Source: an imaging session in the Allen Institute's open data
# Slow brightness changes in motor cortex, and a brain-computer task won without fast control

A mouse was asked to pull a water spout toward its mouth using one cell in its motor cortex. The spout arrived on all 169 trials, although the task was made about ten times harder along the way. That looks like excellent learning. Yet the cell showed no visible bursts and did not respond when a trial began. None of the 24 cells recorded with it showed the usual flashes of an active neuron either.

What these cells did was much slower. All of them brightened over half an hour, typically by about a fifth, and this rise kept the spout moving. On top of it, single cells dimmed or brightened for minutes at a time, largely on their own schedules. The clearest fast event went downward: the tissue darkened when the mouse drank, probably because blood vessels opened above it. The session thus holds three kinds of change, none of which can be read as firing: a shared slow rise that may be optical, private slow swings, and the physical response of the brain to movement.

## The system and the experiment

The cells lay 150 µm below the surface of primary motor cortex, about the top of layer 2/3, in a water-restricted female mouse five and a half months old. A two-photon microscope measured 25 hand-picked spots 58 times a second. They are called cells here, although each also collects light from the surrounding tissue. The microscope recorded three minutes of rest and then 28 minutes of task.

Each trial began with a tone and the spout 7 mm from its drinking position. Whenever one chosen cell, the conditioned cell, was brighter than its typical resting level, the spout advanced, and faster the brighter the cell. It had ten seconds to arrive, and a lick then released water. After a reward and a pause, the cell's signal had to stay low for 0.2 s before the spout withdrew for the next trial. The mouse collected 167 of the 169 rewards. The signal that drove the spout followed the conditioned cell, but imperfectly: for about a third of the time it was frozen, typically for 0.2 s at a stretch.

In published work with this task, mice raise the conditioned neuron's calcium activity within minutes, and more than that of its neighbours (Daie and colleagues, 2026, bioRxiv preprint). One fact limits any comparison. The records for this mouse do not say which fluorescent molecule the cells carried. The animal was bred to express the gene-editing enzyme Cas9, but no injection or edit is listed, and the cell type and stage of training are unknown. This account therefore speaks of brightness and does not equate it with firing.

## 1. The cells gave no sign of ordinary calcium bursts

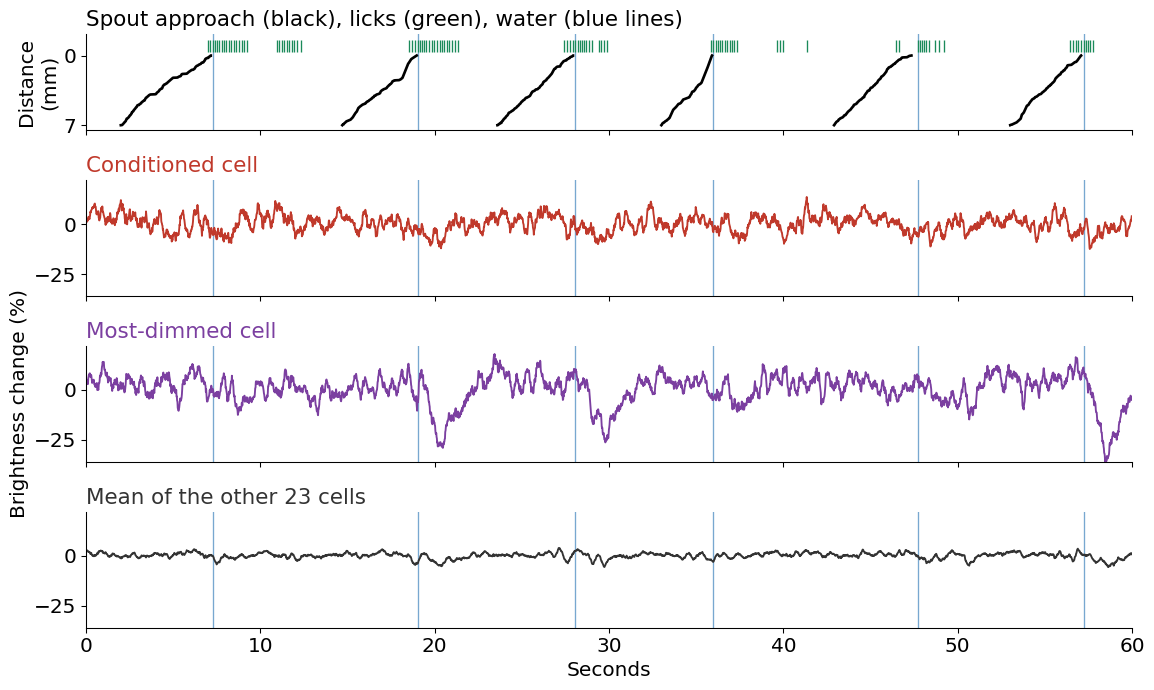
The figure shows one minute from the middle of the task. The spout creeps in steadily on every trial while the conditioned cell only jitters. The large events belong to another cell, and they point down.

A neuron with a working calcium indicator normally sits dim and then flashes, often doubling its brightness. Here, measured over quarter seconds, no cell ever rose more than 36% above its local baseline, at rest or in the task. During the task, drops of more than 20% outnumbered rises of that size by 344 to 141. Fewer than ten rises exceeded 30%. Most came from the cell most sensitive to brain movement, within a second of a reward.

The conditioned cell did flicker, by about 13% from frame to frame. But one frame said almost nothing about the next (correlation 0.04), as expected from the randomness of counting a few photons.

It is unlikely that 25 healthy motor cortex neurons would stay silent through half an hour of licking and drinking. More probably their label did not report spikes, or the spots were not neurons. The label could have been a sensor of slow chemistry, an inert marker, or a calcium indicator that had stopped responding.

## 2. Every cell brightened, and the conditioned cell was not special

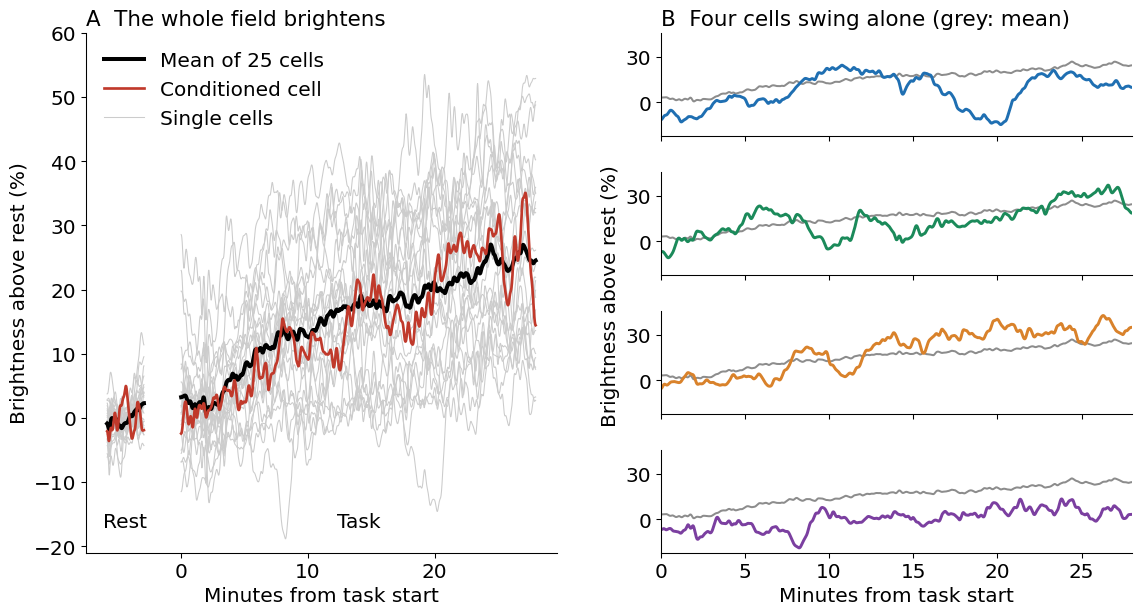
Between the first two and the last two minutes of the task, all 25 cells grew brighter (panel A). The median gain was 22% and the range was 5% to 52%. The conditioned cell gained 25%, which placed it ninth. Reward depended on that cell alone, yet eight cells with no influence on the spout outgained it.

The rise had a shape. The field stayed flat for nearly three minutes of task, climbed about 2% a minute for the next five, and then continued at about 0.7% a minute. It ran opposite to bleaching, which makes a label fade under the laser. The flicker of each cell grew as expected if more photons were arriving, so a drifting electronic baseline is an unlikely cause.

One possibility is a chemical state that builds up in cortex during engaged behaviour. Other work shows that such states exist. Stimulating noradrenaline fibres for 5 to 10 s activates the enzyme protein kinase A in cortical neurons for minutes (Nomura and colleagues, 2020, iScience). Rewards here came about every ten seconds, so any such lingering signal would accumulate. The climb also began about a minute after the task first became harder. This is a guess, and it requires a sensor that the records do not name.

Several observations favour a duller cause. The cells were already brightening during the short rest period, by a median 0.7% a minute. The climb began just after the image shifted by a few micrometres, and the image matched its reference less well as the session went on. Sensitivity to sideways displacement accounted for about 30% of the differences in gain between cells. A slow change in focus or in the light path, or an effect of the laser on the label, could brighten everything at once. The rise is certain, but this session cannot show that it was biological.

## 3. Single cells swung for minutes, largely on their own schedules

The private changes in panel B are harder to explain by optics. The most striking cell, at the top, began to fade 16 minutes into the task. It lost 28% of its brightness over four and a half minutes, while the other cells gained 3%. It then recovered almost fully in under two minutes. The second cell sank into two troughs, lasting about three minutes and a minute and a half. The third stepped up, fell back for two minutes, and stepped up again to stay. The fourth dropped by about 15% for roughly a minute and rebounded past its earlier level.

These four are among the clearest examples of something common. Fifteen of the 25 cells at least once moved about 12% or more against the rest of the field within a minute. There were 37 such swings, 21 up and 16 down. A cell's private deviation was typically 4% in size and persisted for about a minute. Rises and falls were about equally steep, unlike the fast rise and slow decay of a calcium burst.

The large swings did not come together. Swings in different cells fell within 20 s of each other 13 times, against 15 expected by chance. Apart from the session-long trend, the slow changes of two cells had an average correlation of only 0.05. The cells were not wholly independent, however. Five of them shared smaller fluctuations lasting tens of seconds, with correlations of 0.4 to 0.75, which partly tracked the position of the image. The recent rate of licking and reward failed to predict the typical cell's slow changes in stretches of the session held out for testing.

Brain movement contributed something, but does not appear to be the main cause. Measured image position fitted 20% of a typical cell's slow variation, above the chance level of 7%. In held-out stretches it predicted less than 10% for the typical cell, though over a quarter for about four cells. A moving brain also changes all cells at once, in a characteristic pattern of gains and losses. The pattern for sideways movement made up 7% of the private swings, against 8% expected by chance. The largest swing kept at least four fifths of its size once the movement patterns were discounted.

The cause of the large swings therefore seems local to each cell or its immediate surroundings, although depth was tracked too roughly to exclude changes of focus. These swings are the best candidate in the session for a signal from inside the cells. Slow cycles of a second messenger, or changes in acidity or volume, could produce them. So could a small labelled structure moving within the measured spot, or a lasting change in a nearby capillary. The recording does not choose among these.

## 4. Flicker and slow brightening moved the spout

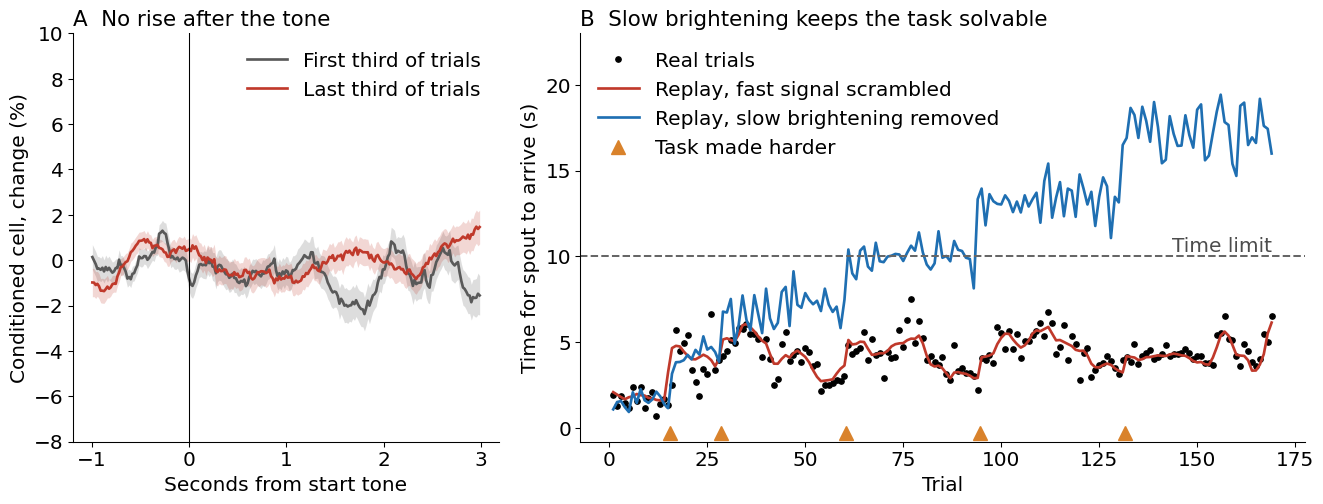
The conditioned cell was no brighter while the spout approached than in the second before the tone, even though that second included the required low spell. The difference was −0.05%, with a standard error of 0.23%, and it did not grow with practice (panel A). No other cell brightened by more than about 0.5% during the approach either.

The spout moved anyway because of how the task was built. Its threshold sat at the middle of the cell's resting flicker. Upward flickers pushed it forward, and downward flickers did not pull it back. Noise alone therefore worked as a ratchet, and the first 15 trials took a median of only 1.6 s. Later the slow rise took over. The cell was above threshold in 54% of frames in the first two minutes and 95% in the last two.

Replaying the recorded brightness through the rules of the task separates these contributions (panel B). With the cell's fast fluctuations scrambled in time and only its slow course kept, all 169 trials still succeeded. The replayed durations followed the real ones closely, with a correlation of 0.82, against 0.87 for the unscrambled signal. With the fast fluctuations kept and the slow rise removed, only 76 trials succeeded, and none of the last 75.

The true timing did give a small advantage, about 0.2 s per trial, which might suggest a trace of control. It is fully accounted for by the cell dimming during drinking, which takes place between approaches.

Most other cells would have served as well. With thresholds scaled to their own resting brightness, 16 of the other 24 would have completed at least 95% of trials, and 11 would have completed all of them.

## 5. A harder task drew no detectable response from the conditioned cell

The experimenter reduced the spout's sensitivity five times, 10.6-fold in total. After each of the first three changes, trials lengthened to nearly 5 s and then shortened to about 3 s before the next change. That sawtooth is just what an animal rising to each new challenge would produce. From the second change onward, the median trial at each level stayed between 4.2 and 4.6 s.

The cell, however, did not answer the changes. Between 30 and 90 s after one, its brightness relative to the other cells had shifted by −1.2% on average. Randomly chosen moments gave −2.4% to +3.0%. The field as a whole gained 1.1% over the same interval, no more than it gained at other times.

The likely explanation is that the adaptation ran the other way. The cell brightened, trials became quick, and the experimenter raised the bar. All five changes came when the cell was running 1% to 3% above its own trend, so a natural fall back could have hidden a small response. Five changes make a weak test, and a slow response common to all cells cannot be excluded. Nor does the result show that the mouse was unable to learn, since its neurons may have changed their firing in ways this label could not reveal.

## 6. Reward brought a quick jolt and then a widespread dimming

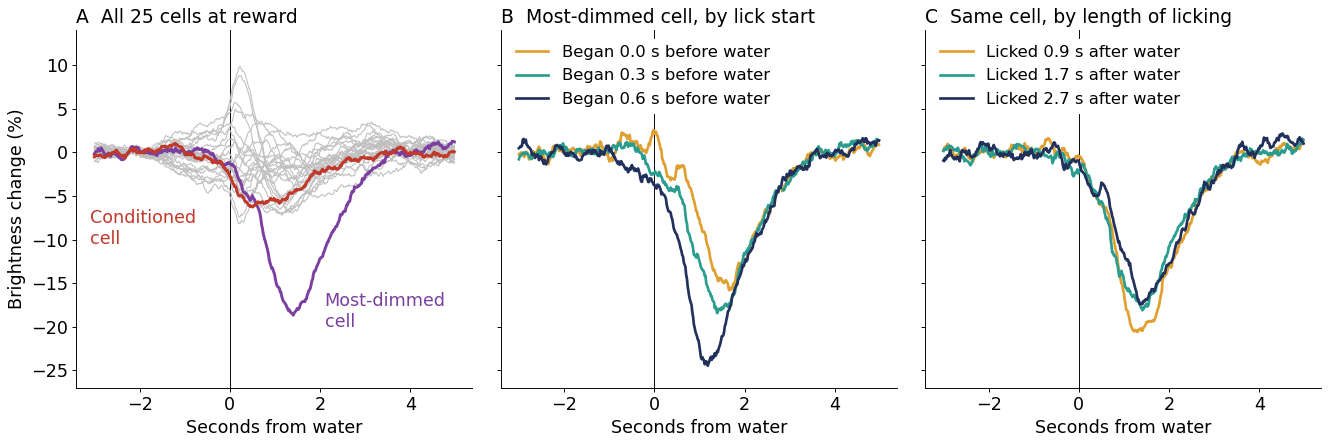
Every cell changed around the time of reward, more than it did around randomly shifted times. The response came in two phases (panel A).

The first peaked about 0.2 s after the water and went in both directions. Four cells reliably brightened, by up to about 10%, and 14 reliably dimmed, by up to 8%. Each cell kept its own sign and size: the patterns from odd and even trials correlated at 0.98. Taken alone, this would pass for a population of reward-excited and reward-inhibited neurons.

Much of it was mechanical. The brain typically slid about 5 µm as the mouse drank, and the microscope's tracking caught up only twice a second. A displacement of 2 µm changed a typical cell's brightness by about 2%, up or down depending on what moved into the measured spot. Each cell's sensitivity to sideways displacement, measured at other times, explained 44% of the differences in this early response (p = 0.002). Movement in depth may explain more. One cell is a possible exception. It was nearly insensitive to sideways shifts, yet it brightened by 5% and was still 2% up a second later.

The second phase had a common sign. Between 1 and 1.8 s after the water, 22 of the 25 cells were below baseline, 18 of them reliably, with a median change of −2.7%. The field was darkest at 1.4 s and had recovered by about 3 s. This shared dimming remained after allowing for sideways movement.

Blood is the probable cause. Brief movements dilate cortical arteries within seconds (reviewed by Zhang and colleagues, 2022, Neurophotonics), and blood absorbs light. Even neurons filled with an inert green protein show behaviour-locked changes in brightness that track vessel width (Yogesh and colleagues, 2025, eLife). Vessels were not measured here, so this is an inference from sign and timing. Loss of focus may contribute, since the rough estimate of depth also shifted by about 3 µm.

## 7. One cell dimmed deeply, and sooner when licking began sooner

One cell stood far outside the rest. It lost 19% of its brightness on average, six to seven times the typical late dimming, and it dipped on 162 of 166 measurable rewards. The dip was deepest 1.4 s after the water and was about 1.5 s wide at half depth. When this cell dipped further, so did the rest of the field (rank correlation 0.62), so it seems to magnify a shared event.

The mouse often began licking just before the spout arrived. When the first lick itself released the water, the cell reached −16% at 1.7 s. When licking began 0.6 s earlier, the cell reached −25% at 1.2 s (panel B), although the recoveries converged on the same course. Across single trials, the dip advanced by only about 0.4 s for each second of head start, and it was tied no more tightly to the first lick than to the water. Licks registered only once the spout was within about a millimetre of its goal, so the true start of movement is uncertain.

Continued licking did not prolong the dip. Bouts that lasted 0.9 s and 2.7 s after the water gave dips of nearly the same width (panel C). The cell thus seems to follow something launched early in the act of drinking, which then runs its own course.

The spout's arrival was not enough. On the two trials in which the mouse did not lick, the cell did not dim. Unrewarded bouts of about two licks produced a dip of only about 2%, but twelve longer ones, of about five licks, produced 7%. Water was therefore not necessary. During rest, too, the cell dipped five times by 13% to 35%, each time with a small shift of the image, and 23 of the other 24 cells dimmed with it on average.

The simplest guess is that this cell lay beside or beneath an arteriole that opened whenever the mouse made a vigorous movement. The main rival is movement of the cell out of focus. The dip was indeed deeper on trials with larger brain shifts, about 25% in the top quarter of trials against 12% in the bottom quarter. But a stronger movement would also dilate vessels more. The cell was less sensitive than most to sideways shifts, and its trough came more than a second after the first jolt.

## What this session shows

In this one mouse, motor cortex cells changed in brightness on separate timescales. Within a fraction of a second they moved with the drinking animal. Over two or three seconds they darkened together, most likely under a pulse of blood. Over minutes they wandered largely independently, and over half an hour they all brightened.

Only the slow changes explain the sustained success at the task, and they did not single out the rewarded cell. The open biological question is what lets one cortical cell lose more than a quarter of its signal and regain it minutes later while the rest of the field carries on. Knowing the label, and imaging an inert second colour in the same cells, would show whether those swings are intracellular signalling or local changes in the tissue.

